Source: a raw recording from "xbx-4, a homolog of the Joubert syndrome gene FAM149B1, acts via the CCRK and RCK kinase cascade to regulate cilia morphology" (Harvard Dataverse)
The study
The authors filmed GFP-tagged XBX-4 in sensory cilia of live wild-type and dyf-18 mutant worms (DYF-18 is the worm CCRK kinase). The deposit also holds kymographs and particle velocity measurements. All recordings were deposited, both those used for kymographs and those set aside; which group this one belongs to is not stated.

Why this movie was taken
It is one of several recordings of amphid cilia, in the head, in the dyf-18 mutant. Grey is GFP::XBX-4, expressed from the xbx-4 promoter (promoter and tag order inferred from the file name). Dendrites and tissue autofluorescence may also appear. It is a single-plane, one-channel (488 nm) time-lapse: 197 frames, 0.301 s apart, 0 to 59.0 s, 512 x 512 px at 0.133 µm per pixel. No stimulus is recorded; age, immobilisation and body orientation are unknown. Frames are lightly smoothed, with fixed contrast and gamma 0.5; the brightest spots may clip, and bleaching is uncorrected. The stack was probably motion-aligned by the authors, so shifting black edges and whole-image jumps or rotations can be artefacts. Out-of-plane structures are missed or blurred.

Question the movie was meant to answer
Where is GFP::XBX-4 in the amphid cilia of a dyf-18 mutant, and does any of it move along them, and if so how?

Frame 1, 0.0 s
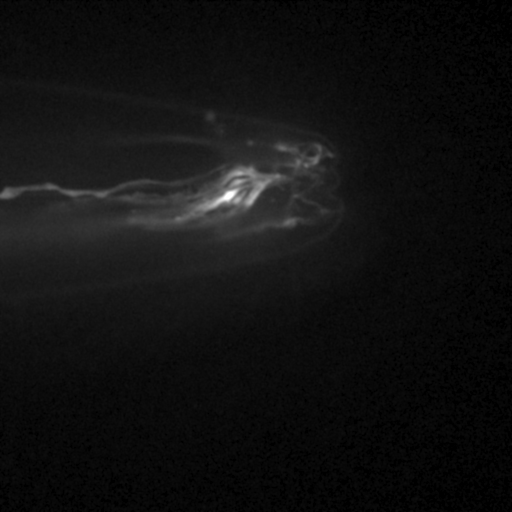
In this dyf-18 mutant, XBX-4 is already abundant in the amphid endings: the tag fills a bundle of slender processes that fan apart and then converge toward the nose, as amphid channel cilia do on their way to the pore. Each amphid neuron sends a dendrite forward from a cell body farther back, outside this field, and ends it in a cilium. Labelled dendrites approach from behind, so the protein is not confined to cilia. It is most concentrated within the fan, perhaps around ciliary bases and proximal segments, although overlapping endings could add to that peak and no base marker is present. Finer labelled endings near the lips probably belong to other sensory neurons.

In wild-type channel cilia, kinesin-II and OSM-3 carry IFT trains outward along doublet microtubules, OSM-3 continues along the distal singlets, and dynein-2 returns them, at roughly a micrometre per second. DYF-18/CCRK acts with the MAK-like kinase DYF-5 to regulate cilium length and IFT. The movie therefore asks whether XBX-4 still enters and travels in cilia when DYF-18 is impaired. Its presence along the bundle suggests entry does not strictly require normal DYF-18, but one frame cannot distinguish moving, diffusing and anchored protein.

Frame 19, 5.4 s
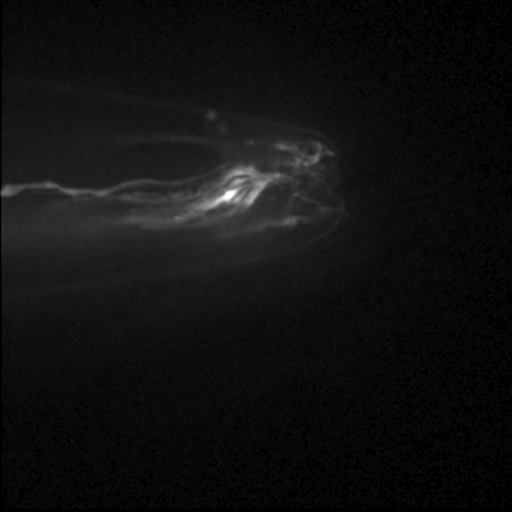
XBX-4 holds its overall distribution over these five seconds. The pool in the fan of amphid endings stays brightest at the same place, the finer processes toward the nose keep their pattern, and no bright packet can be followed outward or back along a cilium. A train moving at about a micrometre per second, as in wild-type IFT, would have covered some 5 µm, much of a channel cilium's length. Most visible XBX-4 is therefore probably retained or exchanging locally, with inflow balanced by outflow, rather than moving as one large cohort.

This does not show that transport has stopped in the dyf-18 mutant: faint trains could cross this bright, overlapping pool unnoticed, and steady traffic leaves the average unchanged. Behind the cilia, the swellings along the labelled dendrite also stay put, so they behave like fixed widenings or local accumulations rather than cargo travelling along the dendrite.

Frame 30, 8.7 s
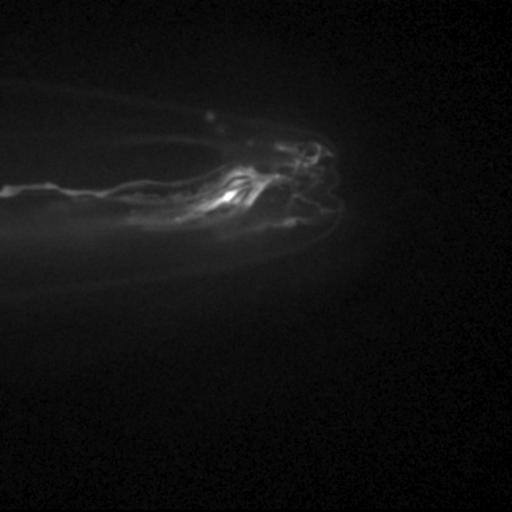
XBX-4 stays in a steady distribution for another 3.3 s: the fan of amphid endings keeps the same brightest pool, and no packet leaves it toward the tips or returns along a cilium. Over this interval an IFT train at wild-type speed would cover about 3 µm, so the lasting peak is unlikely to be a single train. It is more probably protein held near the proximal endings or replaced as fast as it leaves, with overlapping processes adding to it. Trains carrying few XBX-4 molecules could still be hidden in this bright background.

The dendrite's swellings also remain fixed, strengthening the view that they are local widenings or standing accumulations. The slight displacement of the nose structures relative to the fan is probably small head movement or alignment. Amphid cilia are non-motile, and nothing here suggests that they beat or change length.

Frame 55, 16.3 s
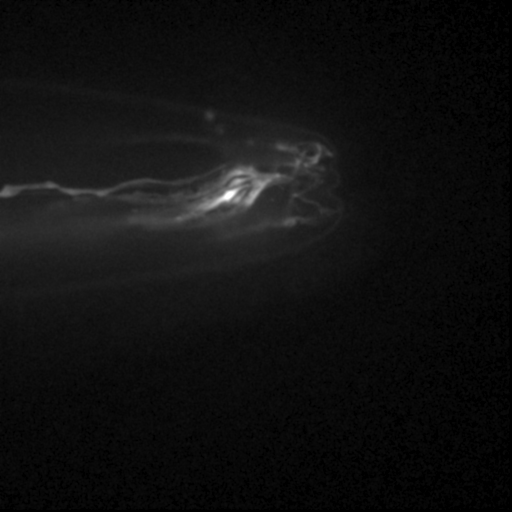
XBX-4 keeps its layout for another 7.6 s, but the brightness is not uniform any more. The brightest pool and the gaps between the fan's processes persist and the dendritic swellings have not moved. The upper curve of the fan, the lower dendrites behind it and the thick base of an ending at the lips each dim by about a tenth, while the main pool loses about 2% and the uppermost dendrite nothing. A fine ending under the curled lip group sharpens at the same time. Bleaching would fade structures at one depth together, so the focal plane has probably moved slightly through the head; loss of XBX-4 from the dimming processes is a less likely reading.

A train at wild-type IFT speed would cover roughly a whole channel cilium in this time, so XBX-4 travelling in such trains could have crossed it once. A pool that outlasts such a transit fits either largely immobile protein, perhaps bound at the membrane or proximal axoneme, or resupply that matches loss. Brightness cannot separate these; following the recovery of a bleached region could. Whether XBX-4 moves in this dyf-18 mutant remains open.

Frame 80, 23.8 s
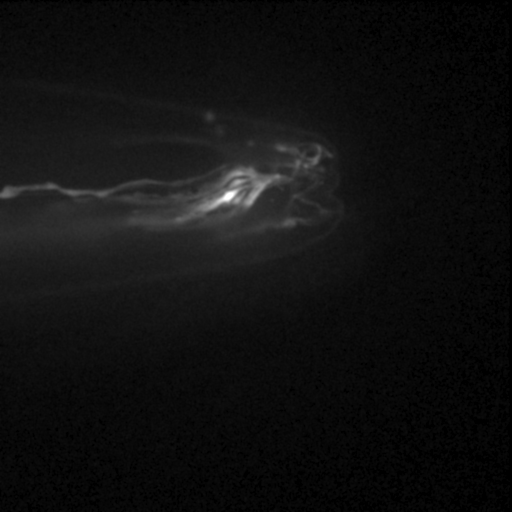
XBX-4 remains at steady state for another 7.5 s: the brightest pool, the separate processes of the amphid fan and the swellings on the dendrite all persist without net redistribution, and no packet can be followed along a cilium.

The convergence of the endings toward the nose shows no progressive gain or loss of XBX-4 either. In other work, loss of DYF-18 or DYF-5 alters axonemal microtubules and cilium length and disturbs IFT, so outward delivery exceeding return could leave cargo stranded distally. No such build-up is visible here, but a mutant cilium has had hours to settle, so any imbalance would probably already be part of its standing pattern rather than develop within seconds. Stable brightness therefore points to retention or balanced exchange of the main pool, while the brightest spot, which may be clipped, could hide small changes. Whether a minor fraction rides IFT trains is still unresolved.

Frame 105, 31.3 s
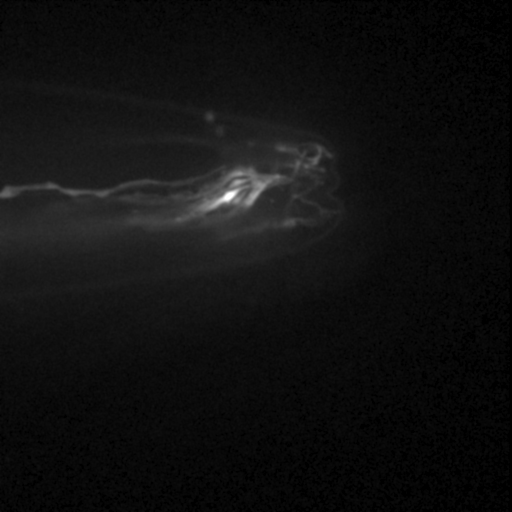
The main XBX-4 pool stays in place for another 7.5 s while the depth being sampled changes. The amphid fan keeps its brightest pool and separate processes, and the dendritic swellings do not move. The fan's upper curve, the lower and middle dendrites behind it and the thick ending base at the lips lose a further 10 to 15% of their signal, mostly late in the interval. At the same time a fine rod under the curled lip group and a thin process between the fan's tip and that group become sharper. Dimming and sharpening in separate cells at once fits a focus shift far better than XBX-4 leaving one ending for another, although some bleaching adds to the loss.

The persistence also bears on diffusion. In other cilia, soluble proteins can spread over several micrometres within seconds to tens of seconds, so a real concentration peak that lasts half a minute needs binding, a diffusion barrier near the ciliary base or continuous local delivery. However, a wider ending or several overlapping endings would look brighter even if XBX-4 were evenly concentrated and freely mobile. Retention is therefore plausible but unproven in this dyf-18 mutant, and a faint IFT-borne fraction remains possible.

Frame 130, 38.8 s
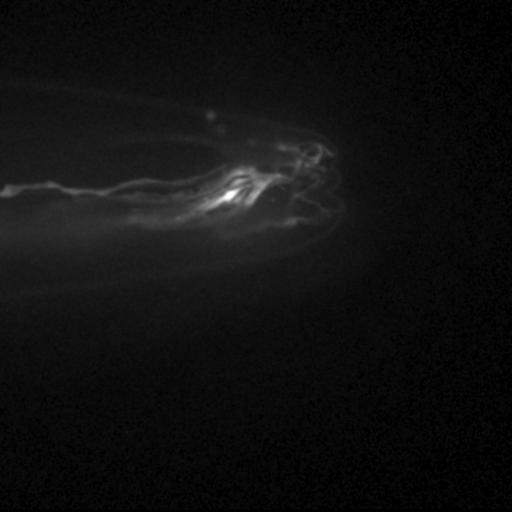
XBX-4 remains at steady state for another 7.5 s. The amphid fan keeps its brightest pool and the gaps between its processes, the dendritic swellings stay in place, and no packet can be followed toward the tips or back.

A faint speck just ahead of the fan gives a small independent test: it holds its position relative to the fan throughout, whereas an IFT train at wild-type speed would have crossed most of a channel cilium. It is therefore not a moving train. It could be a small fixed accumulation of XBX-4, an ending seen end-on or autofluorescence, and it does not clearly lie on a cilium.

The fine endings near the lips also hold their signal and layout, and the rod under the curled group, which had just come into focus, stays visible. The earlier dimming of the fan's upper curve and the lower dendrites has paused as well, so it was not a steady loss of XBX-4. The main pool still fits retention or balanced exchange in this dyf-18 mutant, and a minor IFT-borne fraction remains untested.

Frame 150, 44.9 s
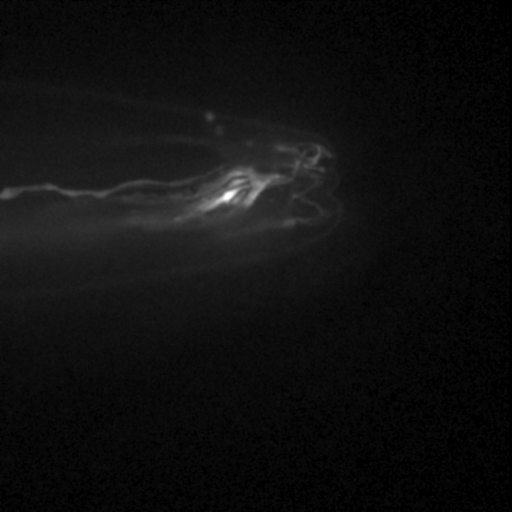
XBX-4 keeps its place for another 6.1 s while the plane through the head shifts again. The amphid fan keeps its brightest pool and the gaps between its processes, the dendritic swellings stay put, and no single packet can be followed outward or back along a cilium. The same retained or balanced pool therefore still dominates what is visible in this dyf-18 mutant.

The rod under the curled lip group gains contrast and now reads as a thin ending with a rounded end, and the thin process running from the fan's tip toward that group is easier to trace. The fan's upper curve, the lower dendrites and the thick ending base at the lips dim further. These changes continue in the direction they took earlier, so the lips are not recovering a former state; different endings are passing into and out of focus. An ending that appears this way is not growing, and its brightening is not XBX-4 arriving. The same effect limits the test for transport near the nose, where an ending crossing the focal plane could hide a faint train or imitate one.

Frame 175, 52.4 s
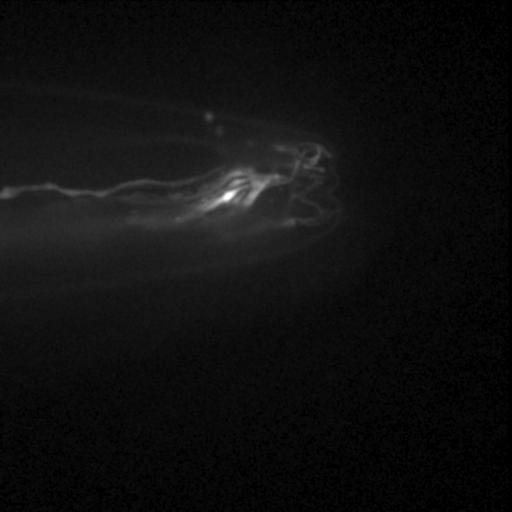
XBX-4 remains at steady state for another 7.5 s. The amphid fan keeps its brightest pool and the gaps between its processes, the dendritic swellings and the faint speck ahead of the fan hold their places, and no packet can be followed along a cilium. The main pool in this dyf-18 mutant has now outlasted several transits' worth of time at wild-type IFT speed, which still fits either retention or balanced exchange. The whole fan dims by about 4% and its upper curve by somewhat more, as expected if slow bleaching and the focus shift both continue.

The clearest change of shape is again at the lips, where the fine endings on the side away from the curled group shift slightly and one shows a clearer loop, while the fan barely moves. A whole process changing outline together is better explained by slight movement of the nose or focus than by XBX-4 travelling within it, so this is not evidence of transport. A minor IFT-borne fraction remains unresolved.

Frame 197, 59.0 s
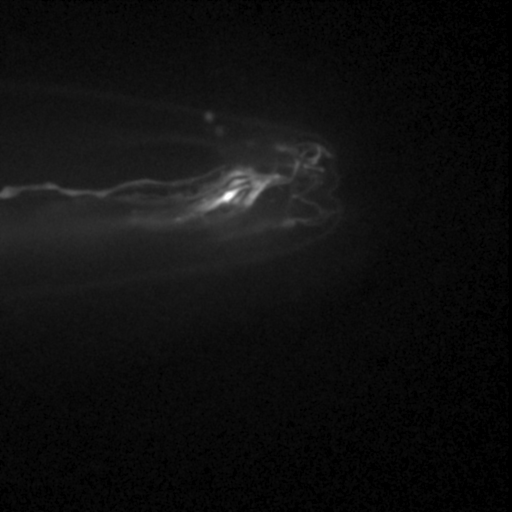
XBX-4 ends the minute in the same places but not at the same brightness. Over these last 6.6 s little changes: the amphid fan keeps its brightest pool and the gaps between its processes, the dendritic swellings stay in place, and the loop among the fine lip endings is less distinct. Since the start, the fan's upper curve has lost about 40% of its signal and the lower dendrites about a third, against at least 17% for the partly clipped main pool and only 4% for the uppermost dendrite. A rod under the curled lip group and a thin process linking that group to the fan's tip have meanwhile become clear. A slow focus shift, with bleaching, explains these opposite changes better than XBX-4 moving between cells.

Followed frame by frame, most fan processes show no coherent traffic in either direction, although outward trains near 1 µm/s carrying about 3 to 5% of the local signal should have stood out there. Only the process leading into the brightest pool gives a weak hint, in the second half-minute, of fluctuations travelling outward at about 0.85 to 1 µm/s; the first half-minute does not clearly show it. For this dyf-18 mutant, then, XBX-4 is present along the amphid bundle and in dendrites, with a persistent main pool. Normal DYF-18 does not appear strictly necessary for that localisation, and IFT-borne movement remains unproven.

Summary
Amphid neurons send dendrites toward the nose and end them in non-motile sensory cilia. In other work, kinesin-II and OSM-3 carry IFT trains outward in these cilia and dynein-2 returns them. DYF-18 activates DYF-5 to restrict cilium length, and XBX-4 acts on DYF-18 (PMC9391949). In this dyf-18 mutant, XBX-4 already filled dendrites and the fan of amphid endings at 0 s, with its brightest pool within the fan.

The layout persisted to 59.0 s: the fan kept its peak and the gaps between its processes, and the dendritic swellings stayed in place. Brightness did not. The fan's upper curve lost about 40% and the lower dendrites about a third, with clear steps between 8.7 and 16.3 s, 23.8 and 31.3 s, and 38.8 and 44.9 s; the partly clipped main pool lost at least 17% and the uppermost dendrite 4%. Meanwhile a fine rod under the curled lip group and a thin process from the fan's tip to that group became clear. Such opposite changes fit a slow focus shift plus bleaching, not transport or growth. A minute covers several transits at wild-type IFT speed, so the main pool is probably either retained or replaced as fast as it leaves. Overlapping or wider endings may add to the peak.

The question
The movie answers the question partly. For location it is fairly clear: XBX-4 lies along the amphid ciliary bundle, most intensely within the fan, and in dendrites (0.0 s, maintained through 59.0 s). Without a base or axoneme marker, its exact compartment is uncertain. It reaches this region despite the dyf-18 mutation.

For movement the answer is mostly negative. Followed at 0.301 s, no single particle could be tracked, and most fan processes showed no coherent motion in either direction. Outward trains near 1 µm/s carrying about 3 to 5% of the local signal should have been detectable on the fan processes tested; weaker ones, or any in the clipped core, could be missed. The process leading into the brightest pool gave a weak hint of outward movement at about 0.85 to 1 µm/s after 29.5 s. It was not clear in the first half, nor in a second recording of what looks like the same head, so it is not secure. One wild-type recording of the same marker showed outward pulses at roughly 0.3 to 0.5 µm/s over about 2 µm near the tip; the stretches examined in another showed none. More animals are needed before saying what the mutation changes.

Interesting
1. The bright amphid bundle narrows several micrometres behind the nose, and one thin process continues toward the curled lip group (clear by 44.9 s). In one wild-type animal XBX-4 instead filled the bundle up to the nose and formed a strong tip pool. XBX-4 may be scarce in mutant distal segments, or they may be misdirected or out of focus. Short cilia are less expected, because losing DYF-18 lengthens cilia in other work (PMC9391949). Confidence is low. Co-label axoneme, membrane and transition zone, and take z-stacks in both genotypes.

2. Some endings near the lips curl into a ring-like outline, present from 0.0 to 59.0 s although its lower arm fades. A similar ring appears in the second recording of the probable same head. This could be abnormal ciliary growth, and the thin link suggests an amphid ending may run close to the ring; overlapping normal endings could look the same. I am confident of the outline, not its cause. Cell-specific membrane markers and dyf-18 rescue would test it.

3. Dendritic swellings keep their position all minute. They could be wide dendrite regions or anchored stores, and are unlikely to be travelling vesicles. Confidence is moderate that they are stationary and low on their cause. A cytosolic marker would reveal volume effects, and photobleaching would measure exchange.

